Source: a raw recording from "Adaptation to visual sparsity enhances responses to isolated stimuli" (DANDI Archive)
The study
The authors image genetically targeted optic-lobe neurons in living, head-fixed flies viewing light and dark patterns. They ask how cells of the ON (brightening) and OFF (darkening) pathways adapt to stimulus sparsity, that is, whether contrast changes are rare and isolated or dense. The optic lobe is built of repeating columns serving neighbouring points of the visual field.

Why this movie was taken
It is one of many recordings, not chosen for what it shows. Mi1 cells (ON-pathway medulla neurons) of a 2-7-day-old female express GCaMP6f (brighter = more calcium) and the light-gated activator Chrimson (UAS-GC6f, UAS-ChrimsonR, R19F01). Top: fluorescence in one plane. Bottom: change from each pixel's median in this clip (grey none, white brighter, black dimmer). The clip is one minute, starting about 0.6 min into a 10-min recording; 168 frames, each averaging 3 raw frames, about 0.36 s apart (rate inferred). Stimuli, activating light and their times are not recorded; scale unknown. Speckle is photon noise; paired black and white edges may be motion, faint stripes stray stimulus light. Alignment jumps were undone in 7 raw frames; remaining whole-image jumps are not neural. Bleaching was not corrected.

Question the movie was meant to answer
Does calcium in Mi1 neurons change during the visual stimulation experiment, where and when, and do different parts of the field change together or separately?

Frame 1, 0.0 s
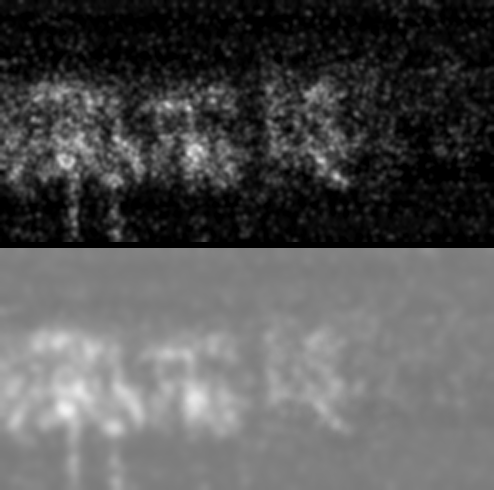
Mi1 neurons carry brightening signals through the medulla, with one cell per column, so neighbouring arbors serve neighbouring points of the fly's view. From other work, light hyperpolarises photoreceptor-driven L1 cells, which reduces their inhibitory glutamate release. Mi1 then depolarises, calcium enters, and Mi1 excites T4 motion detectors with acetylcholine. GCaMP6f reports that calcium, with a decay of several hundred milliseconds that smooths fast voltage changes. Chrimson could also depolarise Mi1 directly, so a rise here need not come from vision. The experiment probes how ON responses depend on whether contrast changes are sparse or dense.

The plane cuts several Mi1 arbors, seen as clusters with an upper and a lower tier of bright neurites joined by thinner processes. These tiers probably belong to different medulla layers, and the two thin fibres leaving the lower edge may lead toward cell bodies, though orientation is not given.

Calcium now appears high: nearly all visible arbors, and both fibres, sit above their one-minute median, strongly in the left and middle clusters and weakly farther right. The rise follows the neurites without paired dark edges, so motion is an unlikely cause. A shared visual response, Chrimson activation or later bleaching could each explain it; following frames should help separate them.

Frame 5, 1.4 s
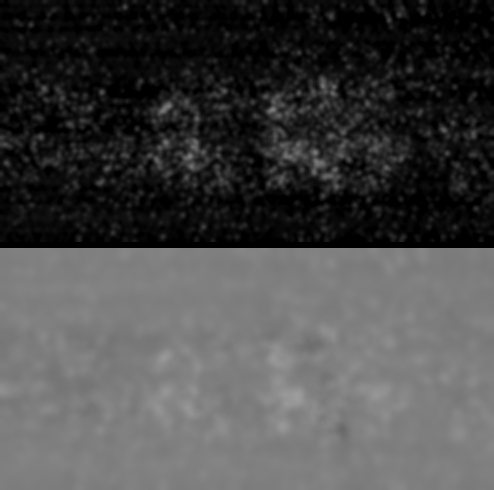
Mi1 calcium peaks in one group of columns after another, then decays, so this is a brief response staggered across the array. The left arbors are strongest at the start and already fading at 0.4 s, when the middle cluster and its right neighbour flare. By 0.7 s that neighbour, including its far side, dominates, and the far right gives its own weak peak. By 1.4 s most arbors are near their median.

This order would fit a bright edge crossing the fly's view, exciting successive columns through the lamina, though the stimulus is unknown. Uniform Chrimson light should excite all columns together, so it now looks less likely. Bleaching cannot explain a rise and fall this fast.

Both tiers rise together, and fibres beneath the middle and right clusters light briefly at 0.4 s, so calcium rises along each cell. The fibres fade before the arbors, perhaps because thin neurites clear calcium faster; they could equally be axons running to another layer.

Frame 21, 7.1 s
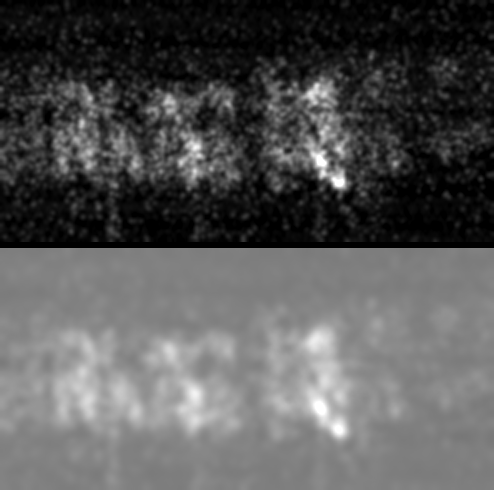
Mi1 columns give a second, weaker response, fall quiet, and then become active again starting with a single cell. At 1.8-2.1 s the middle cluster and its right neighbour rise again from near their medians, at up to half the strength of the first wave, while the left arbors stay flat. This could be a later feature of the same stimulus reaching only those columns.

From 3.2 to 6.0 s most arbors lie below their medians, apart from a faint left rise near 5.0 s. This is probably Mi1 at rest, with calcium cleared by pumps; darkening could also lower calcium by hyperpolarising the cells, but a median that includes active periods cannot separate the two.

At 6.4 s the right neighbour's oblique lower neurite, joining process and upper tuft light as one path while nearly everything else is quiet, so they probably belong to one Mi1 cell driven ahead of its neighbours. The left arbors reach their peak at 6.7 s with fibres lit below, and the middle cluster follows at 7.1 s, when the far right is still weak. The cells are therefore recruited in sequence. Apart from that early cell, the order resembles the first left-to-right wave and would fit another moving bright edge.

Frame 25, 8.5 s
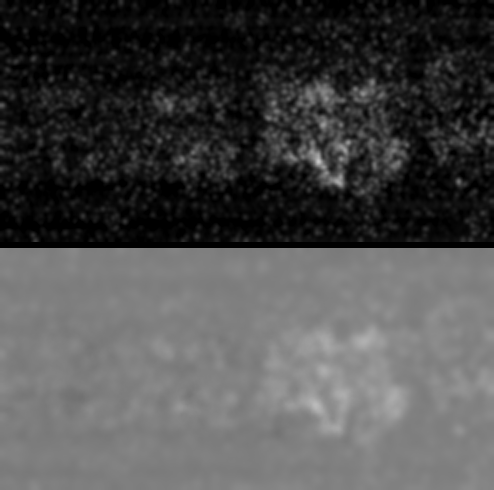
Mi1 columns again reach peak calcium one after another, in the same order as in the first event, so the surge at 7.1 s was part of a staggered response. The left arbors are already fading at 7.5 s, while the middle cluster and the near side of its right neighbour peak. The oblique neurite and the arbors on the far side peak at 7.8 s. By 8.2 s those far-side arbors rival the declining neighbour and the far-right arbors peak; by 8.5 s a residue remains in the right-hand columns.

This repeat, about 7 s after the first, strengthens the idea of a bright edge or bar crossing the fly's view, and makes uniform Chrimson activation less likely. Overlap between columns probably reflects GCaMP6f's slow decay and Mi1's receptive field width.

The fibre below the right neighbour is brightest at 7.5 s, together with that cluster's near-side arbors and just before its oblique neurite peaks. It therefore probably belongs to a near-side column, and its timing needs no special rate of calcium clearance.

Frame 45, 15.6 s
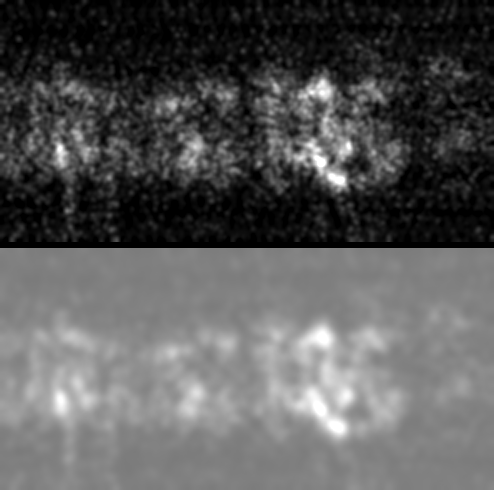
Mi1 columns return to rest after the second wave, show two weaker local responses, and then surge together again. The oblique cell holds out longest, rising slightly again at 8.9 s before calcium falls below its median by 9.6 s. At 11.0 s the left arbors alone rise, peaking near 11.4 s, while the middle cluster and its right neighbour sit below their medians. The oblique cell then becomes active in both tiers, peaking at 11.7 s and fading by 12.1 s. Both responses are gone by 13.1 s.

Such restricted activity shows that columns can signal separately, as expected if small bright features reach different points of the fly's view. A weaker left-to-right sweep is also possible, though the middle cluster shows no clear rise.

At 15.3 s the right neighbour, oblique neurite and far side rise first, with the left and middle still weak; by 15.6 s left, middle and right-neighbour arbors are all strongly active, fibres are lit below and the far right is moderately raised. The right-hand cells lead by only about 0.4 s, and the left shows no early peak, so this is not a repeat of the left-to-right waves. A near-simultaneous visual drive or Chrimson could explain it.

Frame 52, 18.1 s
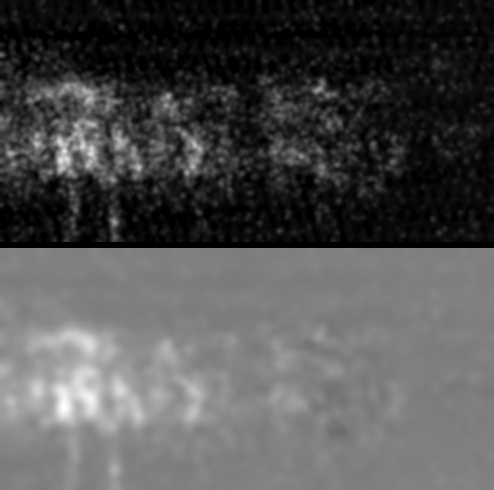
Mi1 columns give two responses here, first almost together and then in sequence from right to left. From 15.6 to 16.3 s the left, middle and right-neighbour arbors stay active together, and all have dimmed by 16.7 s.

By 17.0 s the left and middle arbors have fallen back, while the right neighbour's far side and the far right peak. The right neighbour peaks at 17.4 s as the middle cluster rises, the middle peaks at 17.8 s, and the left arbors are strongest at 18.1 s as the right neighbour nears its median. This probably reflects a bright edge crossing the view in the opposite direction. From other work, Mi1 responds to either direction, and selectivity first arises in T4.

Other flies of this study lacking Chrimson show the same pairing of a joint burst and a sweep at the matching time in their recordings. The joint response is therefore probably visual too: a wide brightening, or an edge moving across the row of columns instead of along it.

The fibre below the right neighbour peaks at 17.4 s with the near-side arbors and fades with them, which again assigns it to a near-side column.

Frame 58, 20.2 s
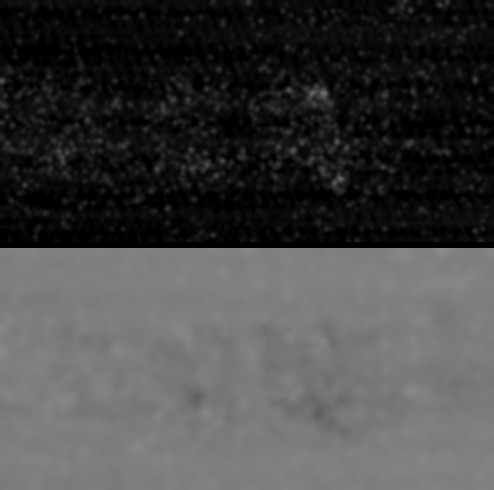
Mi1 calcium finishes its right-to-left wave at the left arbors and then returns to rest across the array. The left arbors are still strongly active at 18.5 s, when the middle cluster has dropped to near its median and the right neighbour is already below it. They weaken sharply by 18.8 s and are near median by 19.5 s. Both tiers fall together, over roughly a second, probably reflecting repolarisation, calcium clearance and GCaMP6f's own decay.

Of the two fibres under the left arbors, the one nearer the middle cluster dims first, while its left-hand partner stays lit at 18.5 s. This fits fibres from different columns following the same sequence.

The right neighbour then stays below its median through 20.2 s, joined by a small part of the middle cluster. This is probably a return to baseline, though darkening-driven hyperpolarisation is possible. The far right cannot be judged at 18.5 and 18.8 s because realignment replaced that edge.

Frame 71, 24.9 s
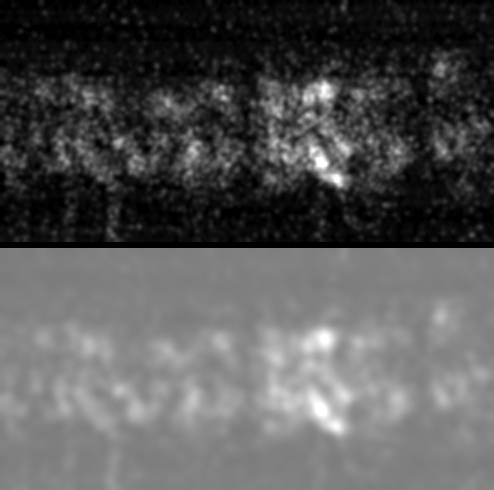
Mi1 neurons rest for about three seconds and then give a widespread response that begins in the right-hand columns. From 20.2 to 23.4 s arbors stay near or below their medians, probably because no brightening reaches their columns. Bands at 21.7 s cross background as well as arbors, so they are not calcium.

From 23.8 to 24.1 s the near side of the right neighbour and the arbors on its far side rise steadily while the oblique cell between them stays below median. At 24.5 s the far-right arbors are almost at full strength and the oblique cell has joined, with the left still near median. A continuing rise on both sides of a dark core is better explained by local visual drive than by an image shift.

By 24.9 s left, middle, right-neighbour and far-right arbors are all active in both tiers, with a fibre lit under the left arbors. The right-hand columns lead the left by roughly half a second, yet all overlap. A broad brightening that reaches their part of the view slightly earlier would fit, as would a fast-moving edge; uniform Chrimson light alone would not predict the lead. The oblique neurite ends brightest, perhaps because its cell holds more GCaMP.

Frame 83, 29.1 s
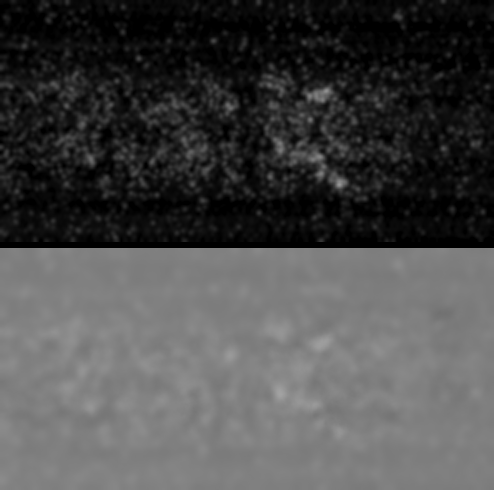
Mi1 neurons give a joint response and then, about 3 s later, a quick right-to-left sweep before returning to rest. In the first, the left, middle and right-neighbour arbors stay active together from 24.9 to 26.3 s, the right neighbour strongest at 25.6 s. That long overlap suggests sustained or repeated shared drive, probably visual.

By 27.0 s most arbors have fallen, but the right neighbour's oblique neurite and upper tuft are rising again along with part of the left group. At 27.3 s the far-right arbors peak again and the far side and oblique cell strengthen. At 27.7 s the middle cluster, right neighbour and far side peak in both tiers, with fibres lit below, as the far right fades. The left arbors are strongest at 28.0 s, when the right neighbour has already dropped by almost half, and a narrow left group is the last to stay bright at 28.4 s. By 29.1 s the array is near median.

This is the order of the 17.0-18.5 s wave, compressed into a little under a second for much of the array. A bright edge crossing in the same direction, perhaps faster or at a different angle, would fit.

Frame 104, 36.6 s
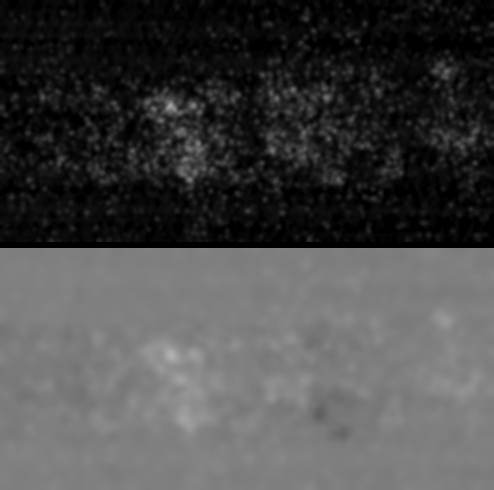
Mi1 columns drop to their lowest calcium in several seconds, then become active in separate patches instead of one broad wave. From about 30 to 31.6 s the middle cluster and right neighbour lie below their medians. This is probably rest, or hyperpolarisation by darkening.

At 32.7 s one slanted neurite in the middle cluster rises faintly while the right neighbour stays low. At 33.7-34.1 s the right neighbour's oblique neurite and upper tuft are active, with a weaker middle response. By 35.5 s the side of the middle cluster facing the right neighbour is strongly active in both tiers and the far right shows one of its clearer responses, while the oblique cell has fallen below median. By 36.2 s activity within the middle cluster has shifted to its left side, and by 36.6 s both it and the far right are weaker.

Active columns on either side of a quiet one argue against uniform Chrimson drive or a single edge exciting the whole array. From the oblique cell through the middle cluster, activity passes slowly leftward over about 2.5 s, so a small bright feature drifting across those columns is possible, with a separate feature exciting the far right.

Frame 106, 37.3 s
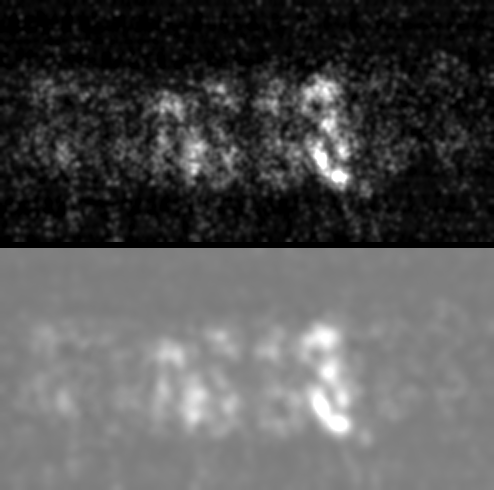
Mi1 cells in the right neighbour column go from below their median to the strongest response in the field within about 0.7 s, while activity also spreads more weakly across the middle and left columns. The upper tuft, joining process and oblique lower neurite are all faintly raised by 36.9 s and bright by 37.3 s. This shared rise supports my guess that they belong to one Mi1 cell, with calcium entering along its length as it depolarises. A faint fibre below the oblique neurite's tip also lights up and may continue from the same cell.

The middle cluster was already active, and its far side joins at 37.3 s with the near side of the right neighbour. The left arbors rise only weakly, and the far right has faded. A brightening centred on the right neighbour's part of the view would fit, as would broad drive with unequal cell responses or GCaMP levels. Arbors look sharper than at 36.6 s, so refocusing may exaggerate the rise, and the earlier dip may be partly defocus.

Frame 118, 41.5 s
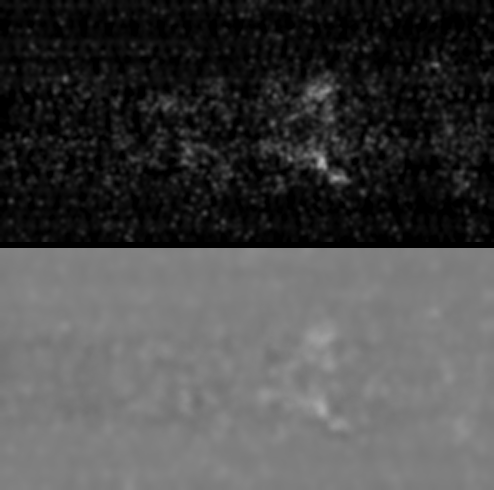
Mi1 columns continue their joint response, pass a left-to-right sweep across the array, and then give a weak local response before resting. By 37.6 s the left arbors join the active middle cluster and right neighbour, and by 38.7 s the left remains raised while the others have largely faded.

At 39.1 s the left arbors are strong with both left fibres lit, while the right neighbour has nearly fallen back. At 39.4 s the middle cluster and right neighbour flare, and at 39.8 s the far side and far right peak as the left fades; most of this is gone by 40.1 s. At 40.8-41.2 s only the middle cluster and right neighbour recover, leaving a weak residue at 41.5 s.

This succession matches the opening 2 s step for step, including the local response afterwards, about 39 s later. A repeated visual stimulus with a bright edge crossing left to right would fit. The quick fall is likewise repeated, so it is probably neural and not loss of focus.

The oblique neurite dominates at 37.3 s, but the arbors around it respond more evenly at 39.4 s. High GCaMP alone therefore cannot explain its prominence; its cell probably also receives different drive.

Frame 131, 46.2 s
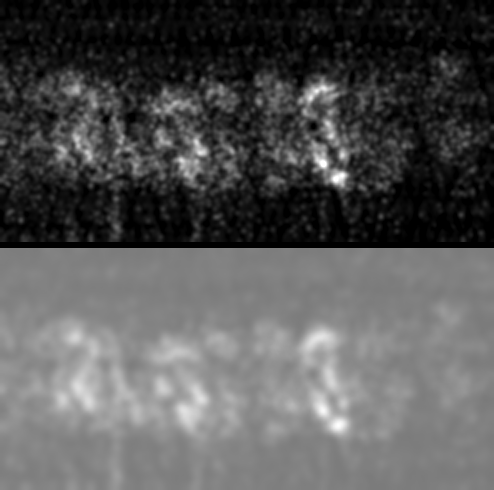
Mi1 neurons fall into one of their quietest phases, then recover from the left arbors first before most of the array becomes strongly active. The right-neighbour residue disappears by 42.2 s, and its oblique neurite stays below median through 44.7 s, deepest near 43.0 s. Raw fluorescence is so faint then that arbors barely stand out, as expected of GCaMP6f at low calcium. Rest and darkening-driven hyperpolarisation remain inseparable.

At 45.4 s the left arbors rise in both tiers while the oblique neurite is still low. A faint band, probably stray light, also lifts the background, but the left rise follows neurites and is stronger. At 45.8 s the left is near full strength with its fibres lit, while the middle and right neighbour are weak. By 46.2 s left, middle and right-neighbour arbors are all active and the far right is weak.

This order fits the start of another left-to-right sweep, although the left has not yet faded. It falls about 39 s after the wave at 7 s, as a repeated stimulus would predict. The upper tuft, joining process and oblique neurite light as one continuous path, again supporting a single cell.

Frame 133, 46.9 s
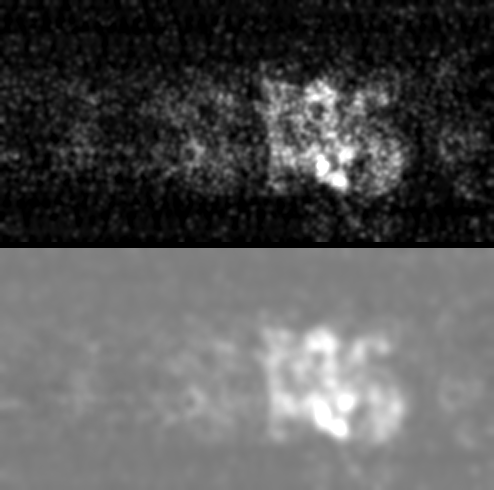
Mi1 columns pass the calcium peak along from left to right, so the surge at 46.2 s was the start of another sweep and shared drive now looks unlikely. The left arbors are already fading at 46.5 s, while the middle cluster holds and the right neighbour strengthens. By 46.9 s the left is almost at median and the middle is weak, whereas the right neighbour's near side, core and far side are all strongly active in both tiers. The handover takes under a second, much as in the earlier left-to-right sweeps, and would fit a bright edge or bar crossing the fly's view again.

The oblique neurite and its tuft were conspicuous before the near-side arbors peaked, but relative to its own range this cell was only partly recruited at 46.2 s. Its apparent lead therefore probably reflects a brighter cell, perhaps with more GCaMP, and recruitment still follows position.

The fibre below the right neighbour is clearest at 46.5 s, as the near-side arbors approach their peak. As in the earlier waves, it belongs most probably to one of those columns.

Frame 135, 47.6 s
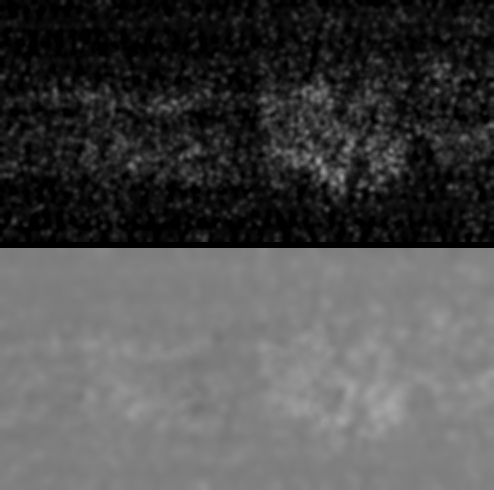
Mi1 columns complete the left-to-right sweep, passing activity to the far-right arbors before calcium falls across the array. At 47.2 s the left and middle arbors are near median and the right neighbour has weakened, while its far side remains active and the far-right arbors peak in both tiers. By 47.6 s the residue is weak and clearest on the right neighbour's far side. This order fits a bright edge or bar leaving the imaged part of the fly's view, with repolarisation, calcium clearance and GCaMP6f decay shaping the fall.

The oblique neurite loses about half its signal by 47.2 s, when the far side stays comparably bright. Its cell therefore clears calcium about as fast as its neighbours, and its longer signals elsewhere probably reflect longer drive. The wave at 7-8.5 s ended with a similar fall at the matching step, so this one is probably neural. The faint lower-left rise at 47.6 s is too weak to call a new response.

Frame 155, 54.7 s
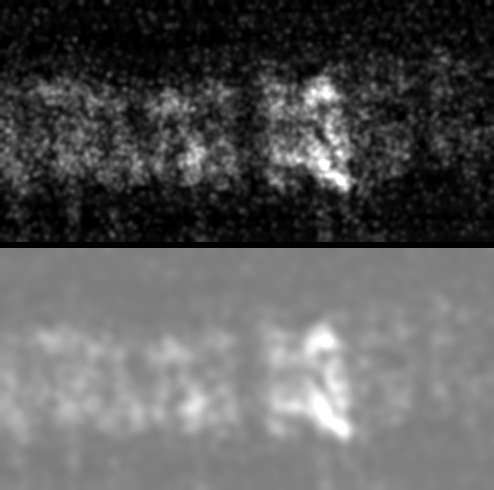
Mi1 columns rest, signal in two small groups one after the other, and then surge, led by a single cell. By 48.6 s the sweep's residue is gone, and the oblique neurite stays below its median through 50.8 s. At 51.1 s a narrow left arbor group alone rises in both tiers. At 52.2 s it has nearly gone while the oblique neurite and its tuft become active, with the cells between them quiet. Such restricted drive fits small bright features exciting individual columns and rules out uniform Chrimson activation of equally responsive cells. Both are gone by 53.6 s.

At 54.0 s the oblique cell alone is active, much as at 6.4 s. By 54.3 s the rest of the right neighbour has joined while left and middle arbors are only beginning to rise, and by 54.7 s left, middle and right neighbour are all strongly active, with fibres lit below and the far right moderately raised. The left shows no early peak, so this is not a left-to-right sweep.

The same succession ran from 7 to 16 s. The sweep and the surge return after 39 s, within a frame, which suggests a repeated stimulus; the local responses come about a second later, so they are less tightly tied to it.

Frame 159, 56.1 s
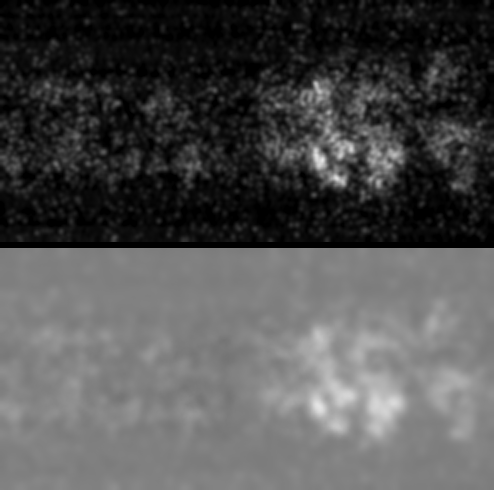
Mi1 columns end their broad response together, and calcium then rises in the columns toward the far right. The left, middle and right-neighbour arbors stay active through 55.0 s, with fibres lit beneath the left group, and all have dimmed by 55.7 s. This joint fall probably reflects shared visual drive ending, followed by calcium clearance and GCaMP6f decay.

By 56.1 s the right neighbour, its far side and the far-right arbors are active in both tiers, while the left and middle sit near their medians. The far side and far right now reach roughly twice their level in the broad response, so low GCaMP alone cannot explain their weakness there; their columns probably received less drive.

The same succession ran from 15.6 to 17.0 s, about 39 s earlier, which strengthens the case for a repeated stimulus sequence. A bright edge starting a right-to-left crossing would fit, but the middle and left columns have not yet followed.

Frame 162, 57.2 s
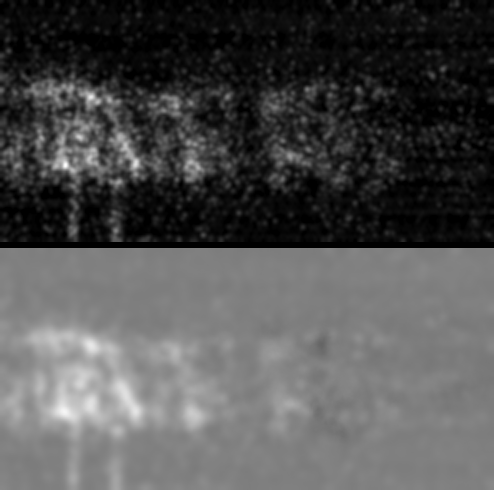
Mi1 columns now complete the right-to-left crossing I left open at 56.1 s, passing the calcium peak across the array in about a second. At 56.4 s the right neighbour's core and near side peak in both tiers as the far right fades. The middle cluster peaks at 56.8 s while the left arbors are rising, and by 57.2 s the left dominates and the right neighbour's core has dipped just below its median. A bright edge exciting successive lamina inputs would fit; uniform Chrimson drive would not.

The fibres follow the same order. The one below the right neighbour is dark at 56.1 s, lit at 56.4 and 56.8 s, then gone, keeping step with that cluster's near-side arbors. Of the left pair, the fibre nearer the middle cluster brightens first, and both are lit by 57.2 s. Each fibre thus shares the timing of one narrow group of arbors, as expected if it carries the signal of that column's cell.

Each step matches the 17.0-18.1 s wave at a lag of about 39 s, so a repeated stimulus sequence now looks very likely.

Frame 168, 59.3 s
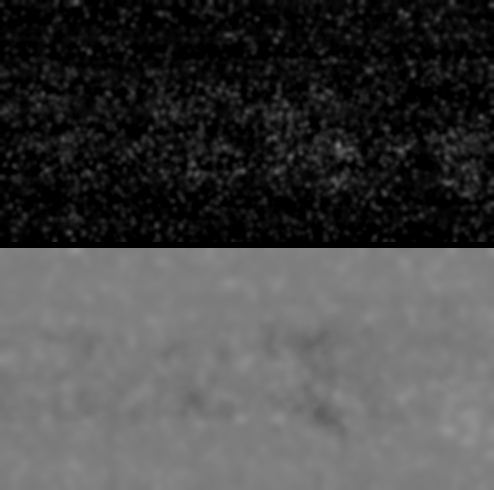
Mi1 columns finish the right-to-left wave at the left arbors, then give a brief extra response centred on the right neighbour before calcium falls across the array. At 57.5 s the left arbors are still strongly active while the middle is fading, and the fibre nearer the middle dims before its left-hand partner, just as at 18.5 s.

The match then breaks. By 57.9 s the left has weakened on the same schedule as before, but the right neighbour, oblique neurite included, goes from about median to strongest, with smaller rises in the middle cluster, far side and far right. At the equivalent time, 18.8 s, the right neighbour lay below median. These cells therefore received an added input, perhaps because a different stimulus began, though Chrimson drive cannot be excluded.

Calcium falls again by 58.2 s, at about the rate of earlier one-frame falls such as 0.7-1.1 s, so no loss of focus is needed. In other work C2 feedback inhibition sharpens the timing of Mi1 responses (PMC13211874) and could help end such brief signals. By 59.3 s the oblique neurite is below median, probably at rest; the far-right rise is too faint to call a response.

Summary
Mi1 neurons carry brightening signals column by column. From other work, light relieves L1 inhibition, Mi1 depolarises, and the calcium reported here by GCaMP6f rises. In this movie calcium usually rose in both arbor tiers together, then cleared within a second or two.

Four waves passed left to right (0-1.1, 6.7-8.5, 39.1-39.8 and 46.2-47.6 s) and three right to left (17.0-18.5, 27.3-28.4 and 56.1-57.5 s). Moving bright edges exciting successive lamina inputs would probably explain them. Joint responses spanned most columns at 15.3-16.3, 24.9-26.3, 37.3-38.3 and 54.3-55.4 s, each followed within about 3 s by a wave. Small groups signalled separately at 6.4, 11.0-12.1, 32.7-36.6 and 51.1-52.2 s. Between events calcium lay near or below median, notably at 3.2-6.0, 20.2-23.4 and 42.2-44.7 s, through rest or darkening-driven hyperpolarisation. The waves and joint responses of the first 18 s all returned 39 s later, almost frame for frame, so a repeated stimulus sequence is very likely.

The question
Yes: Mi1 calcium changes repeatedly, along arbors and their fibres, and columns act both together and separately. The movie clearly shows where, when and how they are coordinated, but answers only partly, because the stimulus and activating light are unrecorded. The main joint bursts and waves are nevertheless probably visual: two flies of this study lacking Chrimson, recorded over a stretch overlapping the first 20 s or so of this clip, show them at matching times. Sequences are clearest at 46.2-47.6 s, ending on the right neighbour's far side, and at 56.1-57.2 s in reverse; the frame at 18.1 s shows the earlier reverse wave reaching the left arbors. Joint activity is clearest at 54.7-55.7 s, and separate activity at 35.5-36.6 and 51.1-52.2 s.

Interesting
1. The right neighbour's far side responds to joint events at about 60% of its level in waves, while the left arbors and oblique cell respond almost equally to both. Mi1 receives feedback inhibition from multicolumnar C2 cells in other work (PMC13211874), so wide stimuli might suppress some columns; equally, the stimulus may cover their view less well. The joint events could also be edges moving across the row of columns. Confidence is low. Mapping receptive fields, then varying spot size and edge direction, would test this.

2. Each fibre below the arbors shares the timing of one narrow arbor group. The one below the right neighbour follows that cluster's near-side arbors in waves of either direction, so it probably belongs to a column there, whose signal spreads along the whole cell. Confidence is moderate. Single-cell labelling and volumetric imaging would trace it.

3. The repeat is exact for the waves and joint bursts but not for everything: small local responses return about 40 instead of 39 s later, and the response at 57.9 s, strongest in the right neighbour, has no counterpart at 18.8 s. The local responses may be less tightly locked to the stimulus, or partly spontaneous; the last could mark a new stimulus, or Chrimson drive. I am fairly sure of the mismatch, not its cause. Repeating a logged stimulus with and without Chrimson light would separate these.

